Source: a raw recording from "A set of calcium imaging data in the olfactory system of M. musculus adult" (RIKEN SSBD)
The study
Two-photon GCaMP imaging of the living adult mouse olfactory system (sensory neurons, their axon terminals in glomeruli, mitral/tufted cells), comparing activity during nasal airflow and during odors at several dilutions.

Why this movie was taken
It is one full-field odor trial of many in the collection. The mouse is tracheotomized, with artificial sniffing, one cycle per 0.6 s (inferred). GCaMP3 (brighter when calcium rises) reports mitral/tufted cells, inferred to be dendrites in glomeruli. Odor: butyric acid 1:100 (from the file name). Stimulus times are not recorded; onset near 55 s is inferred from other sampled trials; offset is unknown. Both panels show the same 509 x 509 µm field. Left: fluorescence, fixed contrast. Right: dF/F against the 48-53 s mean; black no change, red +30%, yellow +80%, white +150% or more, blue -25%, cyan -50%. 88 frames, 0.429 s apart, 3-frame running mean, 39.9-77.3 s of an 81 s recording. No motion or bleaching correction; detector offset not subtracted. Sniffs are not resolved; fast flicker or banding may be aliasing.

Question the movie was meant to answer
Does mitral/tufted cell calcium change around odor delivery, and if so where, when, in which direction and for how long?

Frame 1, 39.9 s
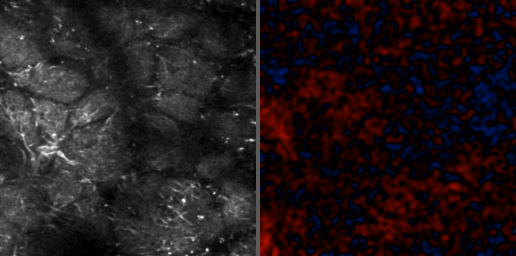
Mitral and tufted cells, the output neurons of the olfactory bulb, each send an apical dendrite into usually one glomerulus, where it branches into a tuft. There, axons of sensory neurons sharing one odorant receptor release glutamate onto the tufts, while local interneurons provide inhibition. The rounded territories here, roughly 50-120 µm across and separated by darker gaps, fit tufts packed into neighbouring glomeruli. The brighter branching strands are probably thicker dendrites entering or crossing them. GCaMP3 reports calcium entering through synaptic receptors and voltage-gated channels, so it follows excitation and spiking more slowly than the voltage itself.

Airflow alone can drive this circuit, because many sensory neurons respond to mechanical force as well as odor. The experiment asks how butyric acid changes that ongoing activity: more receptor input should raise calcium in some glomeruli, whereas lateral inhibition or loss of airflow-driven firing could lower it in others.

About 15 s before the inferred odor onset, the tufts appear to be in an ongoing, unstimulated state. Calcium is modestly above the later reference in groups of glomeruli at the left and below, and slightly under it at the far right. These weak, patchy differences may be spontaneous or airflow-driven activity, although slow tissue drift or noise could contribute. No glomerulus shows a strong, sharply bounded response.

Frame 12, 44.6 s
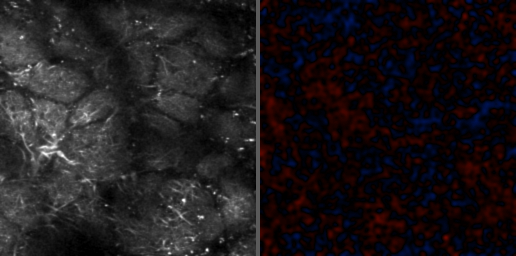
Individual glomeruli are active before the odor, each on its own schedule. The broad rise seen at 39.9 s largely subsides within about a second, too fast for the slow drift suggested earlier, so brief shared activity or a short tissue movement is more likely. At 41.6 s, calcium is modestly raised in three separate territories: the bright oval glomerulus at the upper left, a smaller one across the dark gap from it, and one near the upper edge. The oval one fades first, while the other two still stand out at 42.5 s and are near reference by 43.8 s.

Because these rises follow glomerular outlines, synchronous excitation of tufts sharing one glomerulus is a good explanation, probably driven by a burst of receptor input or by coupling between sister mitral/tufted cells. GCaMP3 decay and frame averaging would stretch a short burst to this length, and aliased sniff-driven activity remains possible. By 44.6 s only weak, diffuse elevation is back, mainly on the left and below.

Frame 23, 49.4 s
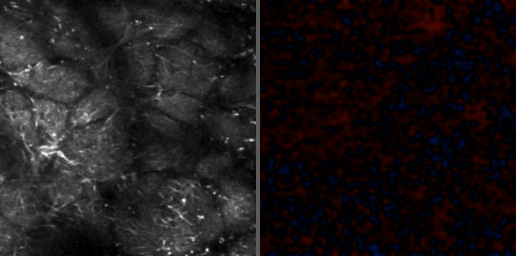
One glomerulus drops below its own reference while its neighbours stay near theirs. The small territory with bright strands, just beneath the upper-left oval glomerulus and on the same side of the central dark gap, goes from about 4% above reference at 44.6 s to about 5% below it at 45.5 s. It stays low, more weakly, through 46.8 s and is back by 47.6 s. At 46.8 s the large lower glomerulus also dips, by only about 1%.

The first dip follows a glomerular outline, so its tufts probably lost calcium together, through a lull in airflow-driven input or inhibition from periglomerular interneurons. Because the reference is an average that includes activity, the dip may be only a gap between bursts; a small focus shift is less likely to affect one glomerulus alone.

By 48.5-49.4 s, calcium is near reference almost everywhere, partly because these frames help define it. A weak local rise near the upper edge at 49.4 s suggests asynchronous baseline activity continues before the odor.

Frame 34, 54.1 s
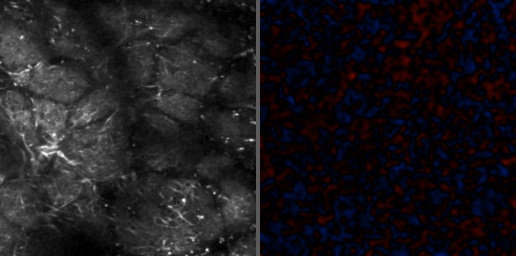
The bulb is still in its pre-odor state, but its background activity is not flat. At 51.5 s calcium slips briefly across much of the field, only about 1% on average but 4-5% in the upper-left oval glomerulus and the strand-rich one beneath it, and it is largely back within a second. A shared lull in airflow-driven firing could do this; the fine strands do not shift sideways, so lateral movement is unlikely.

Two neighbouring glomeruli across the dark gap swing more slowly. The one near the upper edge, raised at 49.4 s, is about 4% below reference by 51.9-52.4 s. The glomerulus beneath it, along the gap, is faintly raised at 50.2 s, dips from 51.5 s and is lowest near 52.8 s. By 54.1 s both are near or slightly above reference. Each tuft group is probably following its own waxing and waning input, shaped by local inhibition. A steady 0.6 s sniff sampled at this frame rate would alias to a rhythm of about 1.5 s, so it explains these longer swings poorly. Because the reference averages part of this cycle, the dips need not be active suppression.

No strong response has begun, and these small changes set the background against which any odor effect must stand out.

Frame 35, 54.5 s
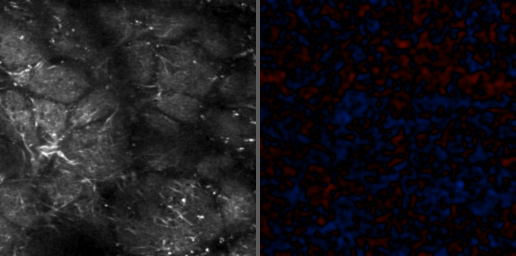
Tuft calcium slips by about 1% across the middle and lower field, while tufts nearer the upper edge stay near or slightly above reference. The dip is clearest in the small strand-rich glomerulus, about 4% below reference, and in parts of the large lower glomeruli. It is neither deeper nor more widely shared than the dip at 51.5 s, so on its own it is not distinguishable from background activity.

The boundary between raised and lowered areas runs nearly straight across the field and cuts through unrelated glomeruli. Because a frame is scanned line by line, this suggests a brief change that began partway through a scan, such as a sniff-locked fluctuation or tissue movement, rather than a true spatial map of inhibition.

A genuine shared loss of airflow-driven input or early inhibition near the inferred odor onset is possible, especially in the strand-rich glomerulus, but one frame cannot establish it. No glomerulus yet shows a strong, sharply bounded excitatory response.

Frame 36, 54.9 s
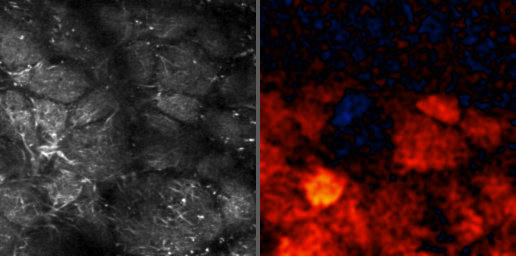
Tufts in many glomeruli gain calcium within one frame interval, the first strong response and close to the inferred butyric acid onset. A small round glomerulus at the lower left leads, rising about 45% on average and nearly 60% in its brightest parts, within a sharp outline. An oval glomerulus right of the central dark gap and the larger territory beneath it rise about 20%, with weaker elevation across much of the lower field. The strands stay in place, so movement is an unlikely cause.

Receptor axons are probably releasing glutamate onto these tufts and driving them to spike; at 1:100, butyric acid may recruit many receptor types. Out-of-focus light could add to the diffuse rise. Because each frame averages three scans and this one probably includes only one after onset, the true jump is likely larger and slightly later than it looks.

The strand-rich glomerulus stays about 5% below reference, no lower than in its pre-odor dips, and the larger one beneath it stays near reference, while neighbours scanned at the same moment rise. Their receptor input may be weaker or later, or local inhibition may be holding them back. The quiet upper third, again cut off nearly straight, may simply have been scanned before onset.

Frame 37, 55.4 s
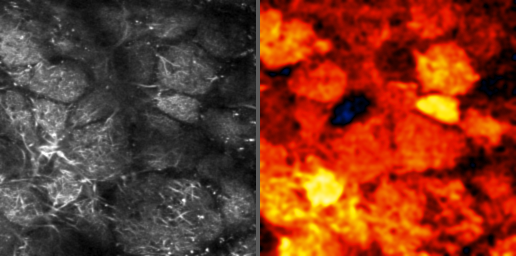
Butyric acid now excites tufts across nearly the whole field, but by very different amounts. The early small round glomerulus reaches roughly +95%, and the oval one right of the dark gap climbs from about +20% to +80%. The large glomerulus above the oval goes from near reference to about +50%. The upper third's sudden rise supports the idea that it was scanned before onset.

The larger glomerulus beneath the strand-rich one now rises about 35%. Neighbours scanned with it rose one frame earlier, so it was truly recruited late, probably through weaker or slower receptor input. The running mean stretches these rises.

The strand-rich glomerulus keeps a slightly below-reference core while surrounding glomeruli are excited. The core is no lower than in its baseline dips, so missing or delayed receptor drive explains it as well as inhibition does. A territory near the top of the gap rises only about 12%, so weak responses are not unique to it. Some of the diffuse rise may be out-of-focus light, which would partly mask suppression.

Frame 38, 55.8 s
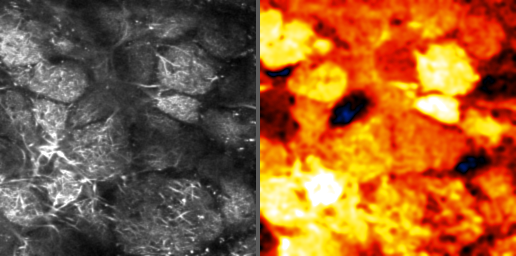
Mitral/tufted tufts are still loading calcium, and the contrast between glomeruli is widening. The small round glomerulus at the lower left reaches display saturation, at least +150%, over most of its area. The oval one right of the gap nears that level, and the large one above it climbs from about +50% to +105%. Receptor input and spiking are probably continuing while GCaMP3 accumulates calcium-bound signal; the running mean smooths the climb.

Thin processes beside the oval glomerulus rise too, as expected if spikes open voltage-gated calcium channels in dendrites outside the tufts.

The territory near the top of the gap now reaches about +35%, so it was slow or weakly driven rather than unresponsive. The strand-rich glomerulus instead keeps its below-reference core, no deeper than before odor, and a small dim territory near the right edge slips slightly below reference while everything around it brightens. The left-edge glomerulus, raised about 17% a frame earlier, has stopped gaining and eases to about +11%. Local inhibition may be holding these tufts down against the field-wide drive, although weak or late receptor input and loss of airflow-driven firing remain possible.

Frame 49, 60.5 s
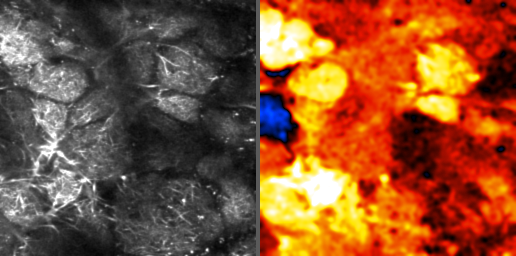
Butyric acid's near-universal onset excitation now splits into responses with different time courses. The larger territory beneath the oval glomerulus drops from almost +50% at 55.8 s to +15% by 56.7 s and to within a few percent of reference on its gap side by 57.5 s, recovering a little by 60.5 s. Its fall begins while tufts above are still gaining calcium, so fading out-of-focus light cannot explain it; delayed interneuron inhibition is likely, perhaps with depressed receptor input.

A glomerulus at the left edge goes from slightly raised to about 15% below reference by 56.7 s and stays near -17%, showing a sustained decrease through inhibition or lost airflow-driven firing. The strand-rich glomerulus turns upward, peaking near +45% at 58.4 s and easing to about +25%, so it is a late responder, probably with slower receptor input or release from early inhibition. The dim territory near the right edge also rises, to about +25%.

The oval glomerulus and the large one above it peak near 56.2 s and then decline, as does the upper edge from 56.7 s, whereas the upper-left and lower-left glomeruli remain strongly active, probably because their receptor input persists.

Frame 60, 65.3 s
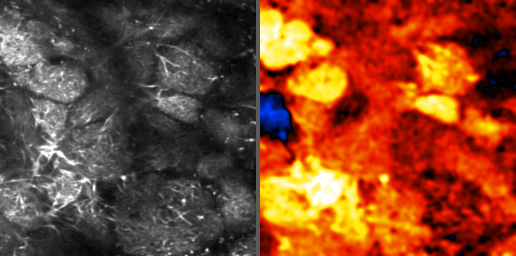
Butyric acid's drive is outlasting its onset by about 10 s, but the glomeruli are still diverging, so this looks like continuing input being reshaped locally rather than one shared decay after odor removal. The upper-left corner tufts slip from about +135% to +110%, and the large glomerulus above the oval one from about +80% to +60%. The oval and small round lower-left glomeruli hold much closer to their 60.5 s levels. Receptor adaptation or growing inhibition probably explains the declines.

The territory beneath the oval glomerulus climbs steadily from about +13% to +23%, suggesting that its delayed inhibition is relaxing. Meanwhile, the strand-rich glomerulus slides from roughly +25% to +12%, its core closer still to reference, so its excitation was transient. Tufts near the right edge also split: the small territory that was low at onset gains calcium to about +40%, while a dim territory above it drifts back to reference.

The left-edge glomerulus stays about 15% below reference, as it has for nearly 9 s, much longer than the baseline dips. This favours maintained inhibition or lost airflow-driven firing over a gap between bursts.

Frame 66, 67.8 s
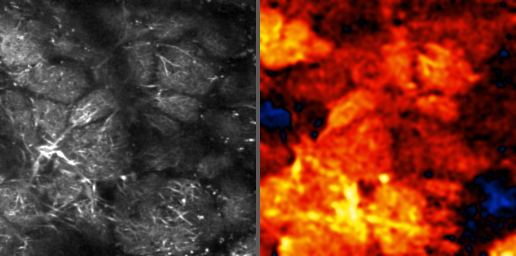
Butyric acid's drive now probably ends, since widespread excitation collapses together from 67.4 s after holding nearly steady through 67.0 s. The oval glomerulus right of the gap falls from about +90% to +35% by 67.8 s, the upper-left oval one from about +70% to +20%, and the small round lower-left one from about +120% to +50%. Once receptor axons release less glutamate, tufts stop firing and clear calcium; a fall within a second fits GCaMP3 decay, slightly smoothed by averaging.

The strand-rich glomerulus does the opposite, jumping from about +15% to +45%, and the one near the top of the gap, left of the large upper-right glomerulus, also rises. Release from lateral inhibition, with rebound firing, is a possible cause; returning airflow-driven input is another. The left-edge glomerulus begins to recover, whereas one near the lower right edge drops from about +30% to slightly below reference, perhaps through lingering inhibition or lost airflow-driven input. These opposite changes argue against movement or a global fade. The large lower glomerulus stays near +40%, and thick processes beside the small round glomerulus hold almost +90%, so their input or firing outlasts the collapse.

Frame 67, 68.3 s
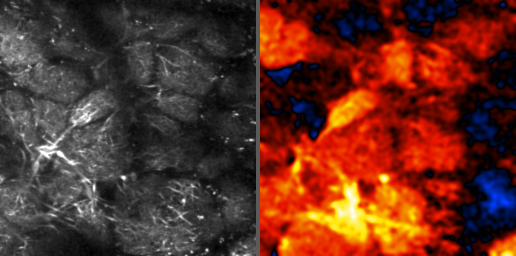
Butyric acid's drive is withdrawing further, leaving a different group of tufts active. The oval glomerulus right of the gap falls from about +35% to +17%, the large one above it from about +40% to +25%, and the upper-left oval one nears reference, as expected while GCaMP3 signal clears after firing slows.

The strand-rich glomerulus keeps climbing, from about +45% to just over +50%, along with the thin process tapering from its base. That process is probably an apical dendrite, so the joint rise fits spiking in the parent cells rather than stray light from fading neighbours. The glomerulus left of the large upper-right one also rises to about +45%, the territory beneath the oval one gains calcium, and the thick branching processes beside the small round glomerulus exceed +100%, now the strongest signal in the field. This makes a positive response to odor withdrawal more likely than slow clearance, whether through release from inhibition or resumed airflow-driven input.

The left-edge glomerulus recovers to slightly above reference, while tufts near the lower right edge fall to about -15%. New below-reference patches along the upper edge may reflect post-odor inhibition or reduced airflow-driven firing.

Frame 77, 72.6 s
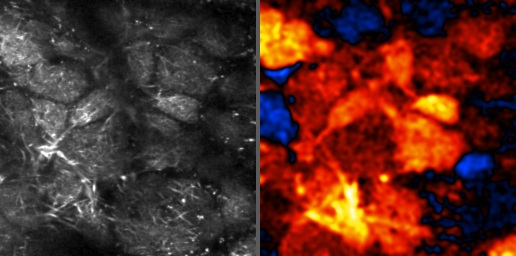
The circuit does not simply relax to baseline: several glomeruli are re-excited after the abrupt collapse. The oval glomerulus right of the gap rebounds from about +17% to almost +60% by 69.1 s and +80% by 69.6 s, then eases to about +65%. The upper-left corner tufts regain calcium over the same interval, and the territory beneath the oval one climbs to about +55%, more than at odor onset, before easing. The thick processes beside the small round glomerulus peak near +120% at 68.7 s and stay the strongest signal. The left-edge glomerulus, back at reference at 68.3 s, sinks again to about -15%.

This is not a return of the odor pattern, because the large upper-right, upper-left oval and far lower-left glomeruli stay weak. Odor offset probably caused a brief pause followed by an after-discharge in selected glomeruli, through release from inhibition or resumed airflow-driven input; lingering odor could add to it. Repeat trials in this field show the same collapse and rebound, so an accidental interruption of delivery is unlikely.

The strand-rich glomerulus slowly fades from about +55% to +40%, and its larger neighbour from +30% to +15%. Most lower-right-edge tufts move back toward reference, but the small right-edge territory, strongly excited late in the odor, falls below reference by 68.7 s and reaches about -20%, so suppression starts and ends glomerulus by glomerulus.

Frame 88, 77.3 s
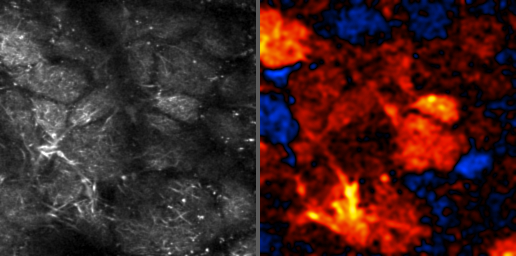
The bulb is winding down slowly, but it has not returned to its pre-odor state about 22 s after the inferred onset. The oval glomerulus right of the gap eases from about +65% to +50%, the territory beneath it from about +40% to +30%, and the upper-left corner tufts from about +60% to +45%. The thick branching processes beside the small round glomerulus fade from about +90% to +60% but remain the strongest extended signal. GCaMP3 clears within about a second, as the 67.8 s collapse showed, so this slower decline probably tracks mitral/tufted firing sustained by lingering odor or recurrent excitation.

The strand-rich glomerulus fades gradually, then drops to about +15% at 77.3 s, together with the one left of the large upper-right glomerulus. Their shared rise and fall fits a transient post-odor rebound. The oval glomerulus does not join that last drop, so it is not a global fade.

Decreases persist: the left-edge glomerulus stays about 12% and the small right-edge territory about 20% below reference. Prolonged inhibition or reduced airflow-driven input is likely. Sideways drift is too small to explain this, although a slow focus change could contribute.

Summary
Mitral and tufted cells gather receptor-axon input in glomerular tufts, where local interneurons shape it. Before odor (39.9-54.5 s), individual glomeruli rose and fell by under about 10% on their own schedules, perhaps with airflow-driven input. At 54.9 s, near the inferred butyric acid onset, tuft calcium began to rise. By 55.8 s most of the field was excited, from about +30% to display saturation; the strand-rich glomerulus and a small right-edge territory had not joined.

Responses then diverged: some tufts stayed strongly active, the territory beneath the oval glomerulus fell almost to reference by 57.5 s, the left-edge glomerulus sank to about -17%, and the strand-rich one rose late and transiently. From 67.4 s many excited tufts lost calcium together while the strand-rich glomerulus rose. The oval glomerulus and the territory beneath it rebounded from 69.1 s. By 77.3 s activity had waned, but excited and below-reference glomeruli remained. Receptor input and lateral inhibition together probably explain this mosaic, though neither was measured. In other anesthetized mice, strong lateral inhibition reaches a mitral/tufted cell from only about 5% of surrounding glomeruli [PMC6367436], which would fit how few glomeruli decreased.

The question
Partly answered. Calcium clearly changes, beginning at 54.9-55.4 s. Most glomeruli rise, strongest in the small round lower-left, upper-left, oval and large upper-right ones. Few fall: the left-edge one from about 56.2 s almost to the end, interrupted near 68 s, and, after the collapse, tufts near the lower right edge briefly and the small right-edge territory to the end. The strand-rich glomerulus is delayed rather than clearly suppressed, since its early low is no deeper than its pre-odor dips. Strong excitation lasts about 12 s, until 67.0-67.4 s, with weaker activity still present at 77.3 s.

The sharp glomerular outlines and opposite signs argue against movement as the main cause, and sideways drift is negligible. Two repeat trials of this field start within one frame of this one and collapse about 12 s later, as expected for a timed odor pulse. However, onset and offset remain inferred, and without an airflow-only control odor causation is not proven. Late decreases may include focus change, and the recording window ends before recovery.

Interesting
1. The response of some glomeruli changes between repeats of the same odor. The strand-rich glomerulus peaks near +140%, +45% and +30% during odor in trials 7, 8 and 9, while the left-edge one goes from about -30% to -17% to reference. If file numbers follow recording order, receptor input may habituate and inhibition weaken with it; low confidence. Repeat with longer gaps, image receptor axons in the same field, and block GABA receptors locally.

2. The shared collapse at 67.4-68.3 s is followed by a rebound by 69.1 s in the oval and upper-left corner glomeruli and in the territory beneath the oval one, while the strand-rich one rises during the collapse itself. All of this recurs in both repeats, so it is probably an offset response, through release from inhibition or returning airflow-driven input; moderately sure that it is real, low confidence in the cause. Record odor concentration, vary odor duration, and stop airflow at offset.

3. Thick branching processes near the small round lower-left glomerulus reach about +120% at 68.7 s and still hold +60 to +75% at 77.3 s, although that glomerulus has largely faded. Their parent cells may keep firing, perhaps serving another glomerulus; low confidence, since a focus shift could brighten them, though the repeats show the same rise. Image volumes with a calcium-insensitive red label, and trace the processes to their cell bodies while recording spikes.

